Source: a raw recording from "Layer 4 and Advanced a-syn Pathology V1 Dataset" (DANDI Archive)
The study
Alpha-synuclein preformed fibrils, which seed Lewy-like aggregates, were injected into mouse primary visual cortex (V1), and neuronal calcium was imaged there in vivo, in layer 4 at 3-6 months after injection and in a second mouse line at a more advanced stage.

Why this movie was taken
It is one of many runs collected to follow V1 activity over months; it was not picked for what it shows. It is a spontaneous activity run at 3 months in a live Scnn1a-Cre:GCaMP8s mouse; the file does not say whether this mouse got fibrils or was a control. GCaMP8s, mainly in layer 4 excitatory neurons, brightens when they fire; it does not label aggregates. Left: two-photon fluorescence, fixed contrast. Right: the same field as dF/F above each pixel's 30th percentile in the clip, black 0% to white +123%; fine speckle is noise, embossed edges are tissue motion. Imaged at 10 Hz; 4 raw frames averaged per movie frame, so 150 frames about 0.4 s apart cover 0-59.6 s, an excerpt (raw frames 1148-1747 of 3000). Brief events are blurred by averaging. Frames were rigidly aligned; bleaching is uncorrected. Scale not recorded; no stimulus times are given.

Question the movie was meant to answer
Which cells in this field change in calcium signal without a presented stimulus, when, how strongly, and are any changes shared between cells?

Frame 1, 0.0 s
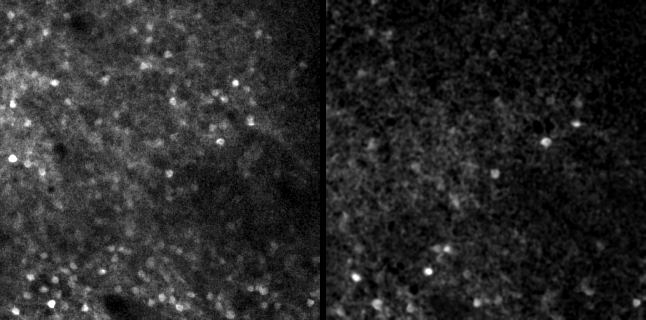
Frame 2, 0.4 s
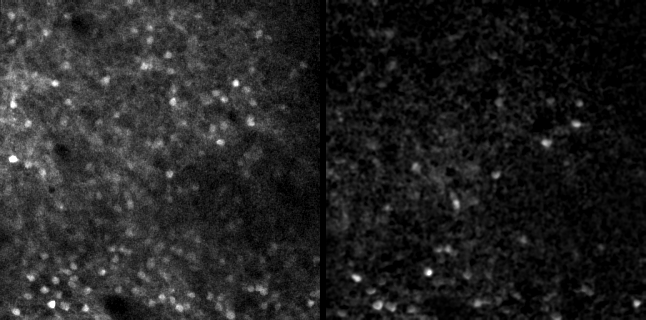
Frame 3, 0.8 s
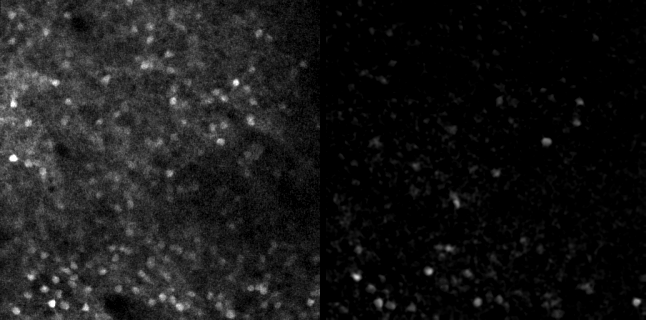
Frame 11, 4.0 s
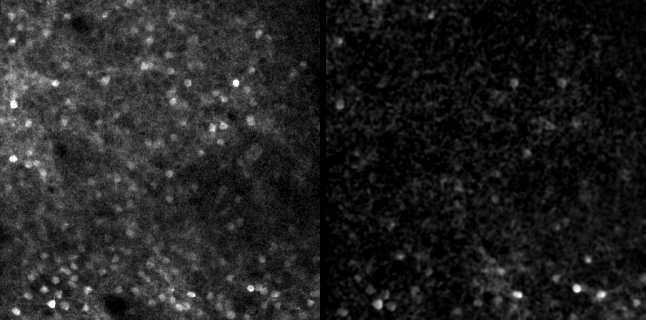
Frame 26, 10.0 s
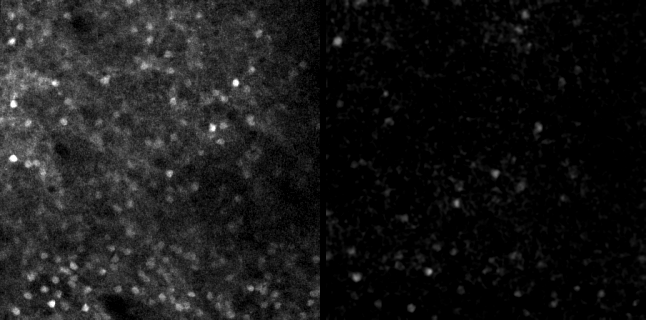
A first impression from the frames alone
Most large neuropil crests are followed by a deep trough about 2-3 s later. From the notes and frames, raised neuropil at 0, 14.4, 33.6-34.0 and 54.8-55.2 s is followed by deep troughs near 2.0, 17, 36 and 57.2 s. The 26.4 s crest is the exception. This regular lag was not noted. It could be a network after-effect such as recurrent inhibition, adaptation or slow arousal oscillation. It also matches the known delay of activity-evoked vessel dilation, and extra blood above the focal plane can absorb light and dim the image. At 56.8 s inactive somata lost about half as much contrast as the neuropil lost brightness, so part of that fall could be multiplicative dimming. At 36 s they kept nearly all their contrast, which argues against dimming there. Four pairs are few, and 0 s is the clip start, so that crest's true peak is unknown.

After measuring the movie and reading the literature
Field-wide background dips without a repeatable delay
In one minute of mouse visual cortex the background glow dipped about two seconds after four of its five highest peaks, but five other recordings gave no clear repeat; at three of the four dips steady cells kept nearly all their contrast, so blocked light alone is not the cause, and a quieter network is likely but unproven.

Two checks went against the finding or my first reading of it. The roughly 2 s lag does not repeat clearly in any of five other movies, and a fall in soma activity is clear at only one of the four troughs once possible dimming is corrected.

The dips themselves are real. Background fluorescence falls across the field to 0.77, 0.90, 0.86 and 0.82 of its median at 2.0, 17.2, 36.0 and 57.2 s, after 4 of the 5 highest crests. Image position and sharpness hold at 3 of 4. The 17.2 s dip follows a registration disturbance, and there steady cells lost more contrast than the neuropil lost brightness, so it is not good evidence for any biology.

The lag is fragile. With the clip-start crest, whose true peak is cut off by the excerpt, it beats surrogates (p 0.002). Without it, depth gives p 0.08-0.10 for four crests and 0.34-0.71 for six or eight. In four other spontaneous runs 8 of 43 crests were followed by a deep trough against 9.2 expected; the same mouse's other run gave 0 of 8. Mouse 1160 does fall further after its crests than before, so suppression in some animals is not excluded.

Absorption alone does not explain three of the four dips. Steady somata kept 0.96, 1.00 and 0.93 of their contrast while neuropil fell to 0.80, 0.90 and 0.83; an injected 18% dimming would have left 0.80-0.84. This comparison came out the same way in 18 of 19 troughs over six movies. Yet contrast did fall in 11 of those 19, and in the same mouse's other run it tracked neuropil with slope 0.82, so some shared dimming is likely. The largest dark vessel-like object did not widen, but some small ones read wider, and vessels above the plane were not imaged. Published population effects of occlusion are near 1%.

Somata and neuropil rise and fall together at zero lag in 6 of 6 movies; here r is 0.58 after gain correction. If all dimming were assumed shared, that correlation would vanish, so it does not prove a neural origin by itself. A mainly neural fall, about 0.6 likely, is inferred; its cause, such as state, movement or input, is untested.

Coherent, state-dependent neuropil fluctuation shared with somata is already described in mouse V1 (PMC5519560). Only the lag would be new, and it did not hold up. No source paper was found, and nothing here can be tied to alpha-synuclein, because treatment is not recorded.

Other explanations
1. Haemodynamic occlusion as main cause (about 0.12; as a minor part about 0.5). For: known in V1 two-photon imaging; contrast losses of 4-7% at 2.0 and 57.2 s; slope 0.82 in the other run of this mouse. Against: 3 of 4 troughs reject dimming alone; abrupt fall; the largest dark object changes area by +1.5, 0, +1.5 and -0.1% at the troughs (MAD 1.7%); published GFP population change at running onset about 1%. But some small objects read wider (the one at (24,79) by 3-7%; two in mouse 1155 by up to 14%, correlation with neuropil -0.70 and -0.74 at zero lag). Zero lag suggests changed out-of-focus glow rather than delayed dilation (inference). Vessels above the plane were not imaged.
2. Motion or focus change (about 0.05 at 2.0, 36.0, 57.2 s; about 0.5 at 17.2 s, where contrast also fell more than neuropil).
3. Real post-crest suppression by inhibition or adaptation (about 0.12). For: 3 of 4 complete large crests, asymmetry in mouse 1160. Against: 26.4 s crest; 0 of 8 in the same mouse's other run; pooled 8 of 43 against 9.2.
4. Laser power or gain drop (about 0.03): would cut steady-soma contrast in step with neuropil, unlike 3 of 4 troughs.
5. Fixed-period arousal oscillation (about 0.05): autocorrelation never below -0.19 in the main movie, while the same measure finds a roughly 4 s rhythm in the grating run (0.50 at 4 s, 0.52 at 8 s).

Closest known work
Nearest: PMC5519560 (passages opened): V1 layer 2/3 neuropil fluctuations coherent over at least 200 um, dependent on brain state, shared with mean soma activity. Same: field-wide neuropil fluctuation tied to somata. Differs: layer 2/3, visual stimulation, no crest-to-trough lag in the passages read. Left as new: only the proposed lag, which did not repeat clearly.
PMC12119086 (passages opened): haemodynamic occlusion in two-photon GFP imaging in V1 and ACC; about 1% population change at running onset, decreases with gratings, inverse relation to vessel cross-section. Same: the rival mechanism. Differs: calcium-insensitive label, much smaller population effect.
PMC8643497 (passages opened): striatal fibril seeding, layer 2/3 somatosensory cortex, more spontaneous activity and synchrony. Differs: region, layer, neuropil corrected for.
PMC5955878 (abstract opening only): V1 neurons and neuropil in absence seizures, most cells suppressed. Differs: seizures.
PMC5030095 (abstract opening only): behavioural-state modulation in V1 layers 2/3 and 4.

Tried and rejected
- Fixed lag in other movies: not found clearly.
- Somatic lull at every trough: not upheld. After steady-cell gain correction it is clear only at 2.0 s, 1 of 4.
- Vessel area of 8 dark objects in each of two movies: no consistent delayed widening, though some small ones read wider.
- Drift and focus: no change at 3 of 4 troughs; a disturbance precedes 17.2 s.
- Dark-level error of 8 units: neuropil ratios stay 0.76-0.83, 0.88-0.91, 0.79-0.85.
- Could processing create it? Averaging, rigid alignment and fixed contrast cannot make a whole-field dip (inference). Display-floor pixels rise only to 2.1-4.2% at the troughs, and the trace uses only pixels that never reach the floor. Excerpting can make the lag: the 0 s crest is cut by the clip start, and 4-5 events in 60 s are few. Averaging of 0.4 s limits lag precision.
- Not runnable: full 3000-frame run, running, pupil, red label, treatment group.

